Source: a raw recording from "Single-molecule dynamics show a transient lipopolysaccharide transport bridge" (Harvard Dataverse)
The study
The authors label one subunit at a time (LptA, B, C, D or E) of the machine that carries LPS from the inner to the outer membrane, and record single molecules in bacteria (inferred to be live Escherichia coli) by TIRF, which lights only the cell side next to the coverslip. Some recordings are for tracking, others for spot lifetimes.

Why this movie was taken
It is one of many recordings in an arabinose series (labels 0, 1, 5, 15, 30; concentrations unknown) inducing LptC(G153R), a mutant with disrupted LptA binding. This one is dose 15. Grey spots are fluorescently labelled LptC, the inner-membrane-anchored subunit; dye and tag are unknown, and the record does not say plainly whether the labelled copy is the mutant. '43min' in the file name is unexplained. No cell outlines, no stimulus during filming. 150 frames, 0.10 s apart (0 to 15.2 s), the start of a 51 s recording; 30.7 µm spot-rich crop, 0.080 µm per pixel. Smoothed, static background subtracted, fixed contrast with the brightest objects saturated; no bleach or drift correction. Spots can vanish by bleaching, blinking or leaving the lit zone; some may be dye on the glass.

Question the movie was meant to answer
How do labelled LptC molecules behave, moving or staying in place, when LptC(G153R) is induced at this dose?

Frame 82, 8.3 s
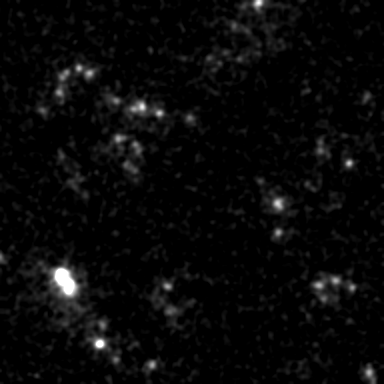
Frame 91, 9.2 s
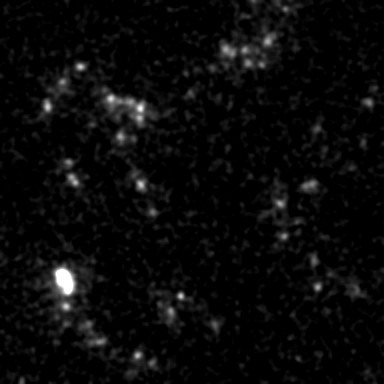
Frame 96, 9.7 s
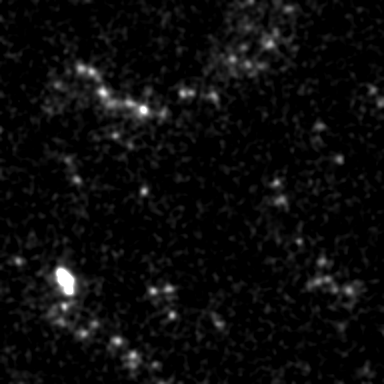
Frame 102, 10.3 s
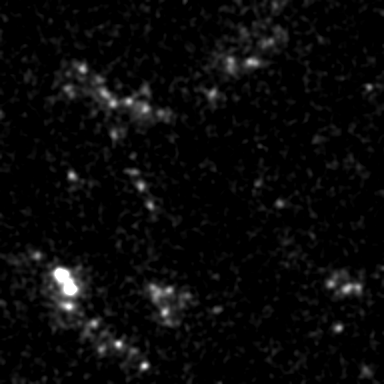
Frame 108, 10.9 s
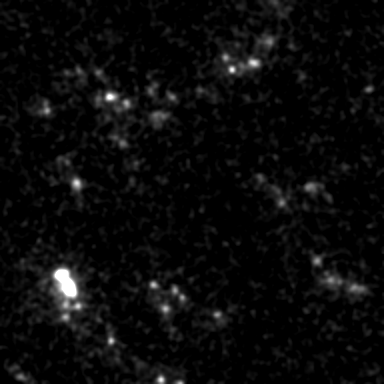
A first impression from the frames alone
About seven LptC sites line up in one row and nearly all stay occupied together for about 0.9 s. Seen: in the close-ups at 9.7, 9.9, 10.3 and 10.4 s, about seven spots lie on a single curved line about 7 µm long. By eye, each returns to nearly the same place in every sheet frame, mostly within about 0.2 to 0.3 µm; six of the sites are already visible at 9.5 s. At 10.4 s neighbours are fairly evenly spaced, roughly 1.2 to 1.6 µm apart. Only about two sites are clear at 10.8 to 10.9 s, and the middle of the row is mostly faint haze by 11.2 s. The notes described separate holds, a creeping member and the row's length, but not an array of this size appearing and dissolving together. Known: TIRF lights only a narrow band where a rod touches the glass, so a linear arrangement is expected, and overlap below the optical limit makes random spacings look more even. Inference: the simultaneous holds are harder to explain, because independent molecules should not all be held, then lost, within about half a second. A cell briefly pressing closer to the glass, a shared change in LptC mobility, or real spaced anchors (LptA bridges or transporter clusters) could each do it. The array also stands out against the summary's finding that firm holding is rare.

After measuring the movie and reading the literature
Seven-spot row is probably chance overlap
In one stretch of one movie, about seven evenly placed labelled LptC spots sit in a row along the bacteria for about a second, but following them shows molecules that mostly arrive and leave at different times, so chance overlap is the likeliest reading, although unusually even spacing and reduced motion leave some doubt.

LptC is the inner-membrane anchor of the machine that moves LPS outward. Labelled LptC is seen here only where cells touch the glass. The first reader saw about seven spots in one curved row, held together for 0.9 s and then lost together.

The row is real in this one event. Every frame from 94 to 106 has six to eight spots along a 9.6 µm line, against a mean of 3.4, with almost no false detections.

The joint gain and loss are not supported. Of nine tracks that make up the row, three start within frames 94-95 and the other six anywhere from 72 to 101; five end within frames 104-109 and four outside. Neither starts nor ends are clustered beyond chance (p 0.96; 0.13-0.58). Shuffling whole tracks in time reproduces the peak and the loss readily (p at least 0.12 each), and both together with p 0.07-0.89 depending on threshold. Simulated independent molecules with matched motion (D 0.14 µm²/s, close to a published value for TatA) give so full a row in 3-7% of cases and so large a loss in about 2%. Since the event was picked by eye from many rows and times, that is weak evidence for coordination.

Four measurements go against chance. Peak and loss together arose in only 3 of 720 simulations. Segment shuffling gave p 0.003-0.04, but it cuts moving tracks. Spacing was as even in only 1 of 92 or 0 of 94 equally full simulated windows. Motion was reduced in the window, 0.66, 0.63 and 0.30 of average at lags 3, 5 and 8, as low in 3-12% of full simulated windows. None is corrected for picking the event afterwards. So a brief shared hold is not excluded, but the spots still move about ten times more, in lag-1 MSD, than a glass-stuck spot.

The row's signal falls from about 67 to 27 by frame 109 while other cells stay steady, so a local change of lit depth remains possible.

Processing could contribute: smoothing and blur merge close spots and so even out gaps, which the simulation includes; fixed background subtraction and threshold sharpen the apparent loss, since 4-5 fainter spots mostly remain at lower thresholds. The 15 s spot-rich crop favours crowded rows.

No such joint event appeared in 9 rows of 4 other movies; a crowded long row recurred in one, without even spacing. Seen: a row of partly drifting spots. Untested: cause, including anchors, bridges or tilt. The source paper could not be opened, so whether it shows this is unchecked.

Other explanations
1) Local change of lit depth or cell tilt, about 15%. For: all four quarters of the row are dim by frames 109-111; haze beside it falls with it (r=0.78). Against: haze may be the spots' own tails; 4 of 9 tracks end outside frames 104-109. Global focus or illumination change excluded: other cells steady (20-27; r=-0.08), bright blob does not fall. Not separately testable without outlines.
2) A shared period of reduced mobility or holding, about 7%. For: MSD ratios 0.66, 0.63, 0.30 (p 0.03, 0.12, 0.05 among full simulated windows). Against: few pairs (8 at lag 8); linker cuts tracks when spots are crowded, though the simulation includes this; spots still move more than the glass spot.
3) Real evenly spaced anchors, about 5%. For: CV matched by 1 of 92 or 0 of 94 simulated windows. Against: tracks range 0.16-1.44 µm along the row over their lives; other3's row has 10-frame mean CV at least 0.34.
4) Noise, duplicated frames, glass-stuck dye: excluded by checks.
5) Other, about 3%.

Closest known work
Nearest opened: PMC4276291 (passages read): E. coli inner-membrane protein as mobile TIRF foci, typically one or two per cell; quotes TatA-GFP D 0.13 µm²/s, close to the value that matches this row. Differs: other proteins, foci of 30-70 copies, no row. Left as new: nothing established; only an uncorrected hint of even spacing and reduced motion in one event. PMC5147803 (passages read): TonB in the inner membrane confined to about 0.27 µm radius, a precedent for brief place-keeping. PMC11898776 (passages read): spatially patterned LPS transport in E. coli, no single LptC rows. PMC10842706: source, not opened.

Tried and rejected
First row path missed the kink; redrawn along the ridge. The lower-threshold comparison of a check used a coarser path too; repeated on the same path at five thresholds in a check. Segment shuffling (p 0.003-0.04) kept as contrary evidence but not relied on, since it cuts moving tracks. Ideal random-point spacing test (p 0.004-0.014 for window means, below 0.001 for hand-picked frame 103) replaced by rendered simulations with equally full windows. Global focus change rejected.

